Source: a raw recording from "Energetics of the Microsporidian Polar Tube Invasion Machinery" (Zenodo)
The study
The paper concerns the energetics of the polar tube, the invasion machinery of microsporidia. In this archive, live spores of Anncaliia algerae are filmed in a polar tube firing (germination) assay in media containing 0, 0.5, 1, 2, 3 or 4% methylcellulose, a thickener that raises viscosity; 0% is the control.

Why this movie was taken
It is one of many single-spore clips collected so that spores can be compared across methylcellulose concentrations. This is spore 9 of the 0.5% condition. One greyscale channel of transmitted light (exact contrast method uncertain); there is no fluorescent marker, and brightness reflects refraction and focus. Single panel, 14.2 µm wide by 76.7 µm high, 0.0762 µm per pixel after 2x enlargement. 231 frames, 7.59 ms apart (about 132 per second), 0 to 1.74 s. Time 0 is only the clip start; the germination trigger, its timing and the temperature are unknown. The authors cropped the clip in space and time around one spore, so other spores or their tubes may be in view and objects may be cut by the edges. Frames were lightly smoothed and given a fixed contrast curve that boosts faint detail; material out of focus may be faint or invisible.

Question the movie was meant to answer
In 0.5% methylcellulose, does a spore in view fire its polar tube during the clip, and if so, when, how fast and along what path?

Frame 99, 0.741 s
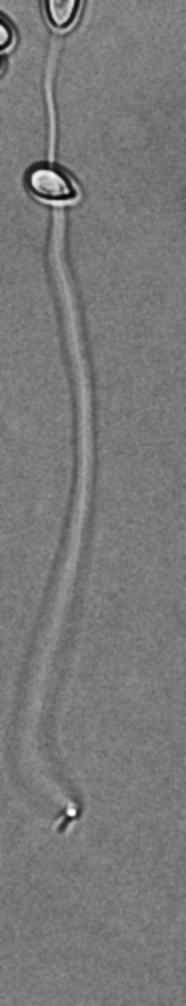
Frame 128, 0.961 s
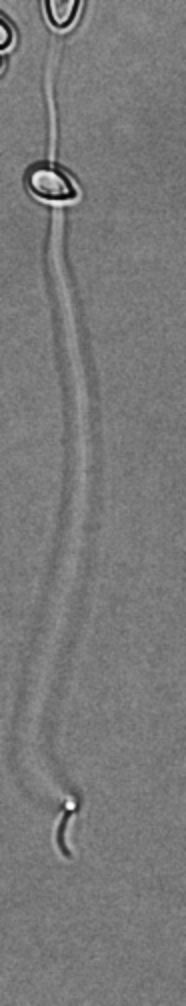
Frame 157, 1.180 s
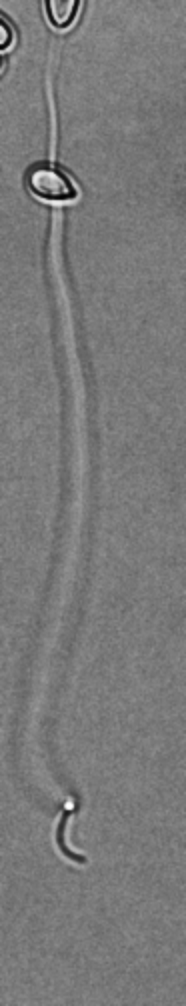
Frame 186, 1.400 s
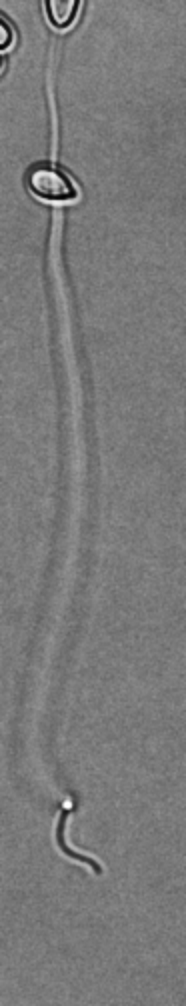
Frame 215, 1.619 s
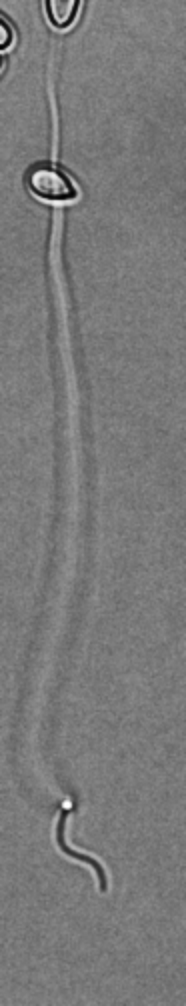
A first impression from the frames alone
A slow creep replaces the expected pause between fast firing and cargo exit, and the cargo appears as it ends. Seen: after the fast burst, with peak tip speed near 350 µm/s, the segment beyond the turn grows for about 0.9 s at only 4-9 µm/s without a real pause. It lengthens from about 1.8 to 8 µm, and a bright body then appears at the tip at about 1.634 s. Established: a static phase between elongation and cargo release has been described. Inference: at lower magnification or frame rate this creep would look like a pause. The last stretch of eversion may be the slow step that gates sporoplasm release, limited by friction in the lumen or by cargo already packed behind the uneverted wall. Viscous drag on a tip this slow is small, so an internal limit is more likely. Some early lengthening could be tube tilting into focus.

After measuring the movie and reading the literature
Microsporidian tubes still creep during the "static" phase
In this microsporidian spore the last few micrometres of the infection tube kept coming out for nearly a second, at about one fiftieth of the peak speed, until the parasite's cell appeared at the tip.

What cannot be settled comes first: these clips have no depth, no cargo label and no wall label, so whether finishing the tube permits release is untested.

A microsporidian spore infects by turning a long thin tube inside out and passing its own cell body through it. In Anncaliia algerae the sequence is described as fast elongation, a static phase, then exit of the cargo.

In this spore the static phase is not static. The tube fires at about 360 µm/s at its peak. Its tip then turns sharply and lays down a further segment for about 0.9 s, going from 2.0 to 8.0 µm between frames 99 and 215, mostly at 6-8 µm/s. Curves already laid stay within 0.23 µm, and a bystander spore keeps its place and focus, so projection or stage motion is unlikely to have made the last 0.65 s. The first quarter second may include tilt.

Two details of the first reading change. The creep includes a near-stall of about 0.1 s, and the tip is moving again when the cargo appears at frame 217.

Counting this movie, growth continued up to release in 4 of 4 spores that released cargo: three measured, one by eye in three dimensions. A clear acceleration before release was seen in only one, the 2% spore (4 to 20 µm/s), which was partly hidden by another spore; spore 1 at 0.5% stayed near 8 µm/s. Two spores without cargo in their clips, at 0% and 1%, also crept and then nearly stopped. So creep alone does not predict release, and they may have released later.

The cause is open. The fiftyfold fall in speed within one medium makes outside drag a weak explanation, but viscosity was not tested: the one 0% spore crept mostly more slowly and released nothing. The spore body loses brightness by about 0.9 s, which fits contents waiting in the tube, but is not a cargo label. Simple loss of pressure, or contact with glass, remains possible.

The nearest paper opened says that tube length does not change for 790 ± 360 ms; the source paper keeps that phase and fits a plateau, though plots I could not see may contain the creep. A review cites delayed opening of the tube end, and fixed-cell staining suggested tubes not fully extruded while cargo is in transit. What is left as new is the measured slow growth during that phase. The 1992 discharge study was not available. Kymographs of the tube end in all archived spores, with labelled cargo in three dimensions, would be the test.

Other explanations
1. Tilt or sinking into focus: possible for the first 0.25 s of the main movie; disfavoured for the later 0.65 s (fixed path, constant darkness, moving tip). Possible contributor in spore 3, spore 1 and 0% spore 2, which curve through focus. About 5% for the whole main effect.
2. Whole tube sliding forward: disfavoured in the main movie (laid curves and turn stay); not tested elsewhere. About 5%.
3. Ordinary tail of elongation as driving pressure runs down, with no gating role: not excluded, about 45%. For: creep also occurs in 2 of 2 spores without cargo in the clip, and there it dies away. Against: in the main movie the rate is roughly constant until the near-stall.
4. Tip slowed by glass or by another object: not excluded in the main movie, where the distal segment lies in one focal plane after a sharp turn (about 15%); in 2% spore 5 the tube passes another spore. Less likely in spores 1 and 3.
5. Stretch by cargo pressure rather than eversion: could explain the last few frames; not separable without a wall label.
6. Added viscosity: not cleanly tested. The single 0% spore also creeps, not faster, but released no cargo.

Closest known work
NEAREST: PMC7526891 (opened, passages; PLoS Pathog 2020). Same species and a similar germination assay; static phase of 790 ± 360 ms with unchanging length, 90% extension at 830 ± 170 ms, hooked end, nuclei entering before full extension and pausing in the tube. What is left as new: the tip keeps growing through that phase, with measured rates, in the spores counted here. Its Fig 4b raw traces were not seen and may show a slow approach to the maximum. It also reports incomplete germinations stuck in phase 1 or 2, which fits the two spores without cargo.
PMC10381864 (opened, passages; review): cites delayed opening of a closed tube end as a cause of the nuclear pause. Same gating idea; no slow terminal eversion in the passages read.
PMC10229552 (opened, passages): fixed A. algerae; PTP4 and PTP7 only at the tube end, PTP3 absent there; ends unlabelled in some spores with sporoplasm inside or in transit, read as tubes not fully extruded. Static evidence, no dynamics.
PMC10942582 (opened, passages): source paper, as above.
PMC10931468 (opened, passages): V. necatrix; elongation, stasis, shortening, 15 frames per second.
PMC10865828: found by search, not opened. Frixione et al. 1992: not available, could contain this.

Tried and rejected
AGAINST MY READING. Near-stall before release in the main movie. No acceleration before exit in 0.5% spore 1 (7.9 then 8.1 µm/s), so my earlier wording that the tip surges in several spores is withdrawn: clear in 1 of 4 cargo-releasing spores. That one (2% spore 5, 4.3 then 20 µm/s) was hidden behind another spore until about frame 144. Two no-cargo spores also creep, so creep does not by itself predict release. The 0% rates are mostly lower than the methylcellulose ones.
MEASUREMENT FAILURES. Early frames of the a check main trace (threshold caught the turn). Spore 1 frames 85-100, 0.19 µm/s, threshold failure. 0% spore 2 total length: mask cut the tip above row 45, replaced by a distal kymograph, whose 5.2 µm/s window (frames 200-240) may be inflated by a bend coming into focus; a sudden change of tip shape near frames 150-160 is projection or motion. Spore 3 growth at frames 151-157 may be tilt from end-on. The steep rise after frame 217 in a check is the cargo's dark rim. Periodic stepping: looks stepped, but the spectrum is dominated by slow drift and failed frames; no period claimed.

